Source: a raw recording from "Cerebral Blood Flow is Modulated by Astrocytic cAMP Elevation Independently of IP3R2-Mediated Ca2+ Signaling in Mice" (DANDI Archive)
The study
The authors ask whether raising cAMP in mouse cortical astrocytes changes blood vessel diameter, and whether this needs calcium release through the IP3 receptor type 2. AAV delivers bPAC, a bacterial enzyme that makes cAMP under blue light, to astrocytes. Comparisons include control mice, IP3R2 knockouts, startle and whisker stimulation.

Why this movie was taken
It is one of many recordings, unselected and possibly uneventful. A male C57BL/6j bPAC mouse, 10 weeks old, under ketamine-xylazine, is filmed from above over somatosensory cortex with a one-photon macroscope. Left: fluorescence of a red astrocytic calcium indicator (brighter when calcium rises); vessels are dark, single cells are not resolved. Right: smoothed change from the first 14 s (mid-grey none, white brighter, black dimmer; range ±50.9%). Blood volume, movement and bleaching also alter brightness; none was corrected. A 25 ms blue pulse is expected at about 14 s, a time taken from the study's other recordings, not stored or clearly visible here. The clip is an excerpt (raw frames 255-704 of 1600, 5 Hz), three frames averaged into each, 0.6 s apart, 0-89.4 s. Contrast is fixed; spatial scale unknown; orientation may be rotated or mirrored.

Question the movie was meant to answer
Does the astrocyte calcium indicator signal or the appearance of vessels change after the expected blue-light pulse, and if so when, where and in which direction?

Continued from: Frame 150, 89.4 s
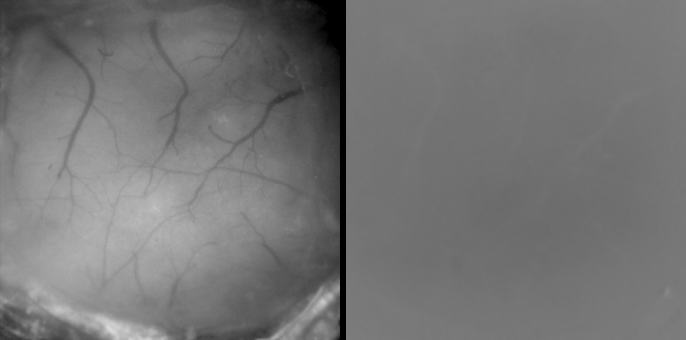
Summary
Astrocytes fill the cortex and wrap its vessels, and their pooled calcium indicator surrounds dark, blood-filled pial trunks. In the study's design, a blue pulse lets bPAC make cAMP inside these cells. Calcium stayed near rest until 14.4 s, rose faintly by 15.6 s and clearly by 16.2 s. It then climbed together in the central and lower cortex and an upper band, with no travelling front; weaker margins peaked only 0.6-1 s later. The core exceeded the map's limit of about 51%, with its saturated area largest at 19.2-19.8 s. This suits a slow internal cascade, probably store release, outlasting the light; in sperm, one 200 ms pulse on bPAC alters beating for many seconds (PMC4298566). From about 20 s clearance outpaced supply, with losses shrinking as the load fell: the core was near 19% at 25.8 s and crossed baseline at about 33.5 s, after most other cortex. Signal then settled about 8% down in the central and lower cortex by 42-47 s and eased to about 7% down at 89.4 s. No pial trunk dilated.

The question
Partly. The calcium signal clearly increases about 1-2 s after the expected pulse, most in the central and lower cortex and less in the upper band (16.2-18.6 s). It peaks 5-6 s after the pulse and returns to baseline between about 30.5 and 33.5 s; a shallow decrease follows (36.0-89.4 s). Two control recordings given the same pulse show no rise, only a slow 2-3% dimming by the end, so an optical effect of the light is unlikely and a bPAC-dependent response is well supported. The pulse time is inferred, and cAMP itself is not measured. Vessel appearance is not settled. Dark lines in the map during the rise (18.0 s) mainly reflect unequal brightening. Faint lighter lines later (from 36.0 s, strongest at 89.4 s) come with apparent narrowing of about 2% in two trunks and none in the third, too small to establish constriction. Large-trunk dilation of 3% or more would have been detected; small or fine-vessel changes could be missed.

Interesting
1. The lasting undershoot is deeper than control dimming, so bleaching probably explains only part of it. The rest could mean calcium below rest, depleted stores or extra blood, which in other work does change apparent fluorescence even of a calcium-insensitive protein (PMC12119086). I am confident of the dimming, not its cause. A calcium-insensitive red protein or simultaneous haemoglobin imaging would separate these.

2. By 47.4 s, cortex that rose most had sunk most, yet the first places to dip, at 32.4 s, were a flank of the core and part of the upper band, both strong responders. A recording from the same mouse shows the same flank recovering ahead of the core centre. Local differences in clearance or blood supply could explain this. I am confident of the timing. Central illumination and expression could create some of the depth match; expression maps and regional blood-volume imaging would test it.

3. All three large trunks carry steady lighter traces late on, strengthening slightly while the tissue is flat. Slight narrowing, fewer red cells or altered oxygenation could produce them, but weaker lines appear in control mice too, so they are not specific to the calcium response. Two-photon diameter measurements with a plasma dye, in bPAC and light-only control mice, would test this.

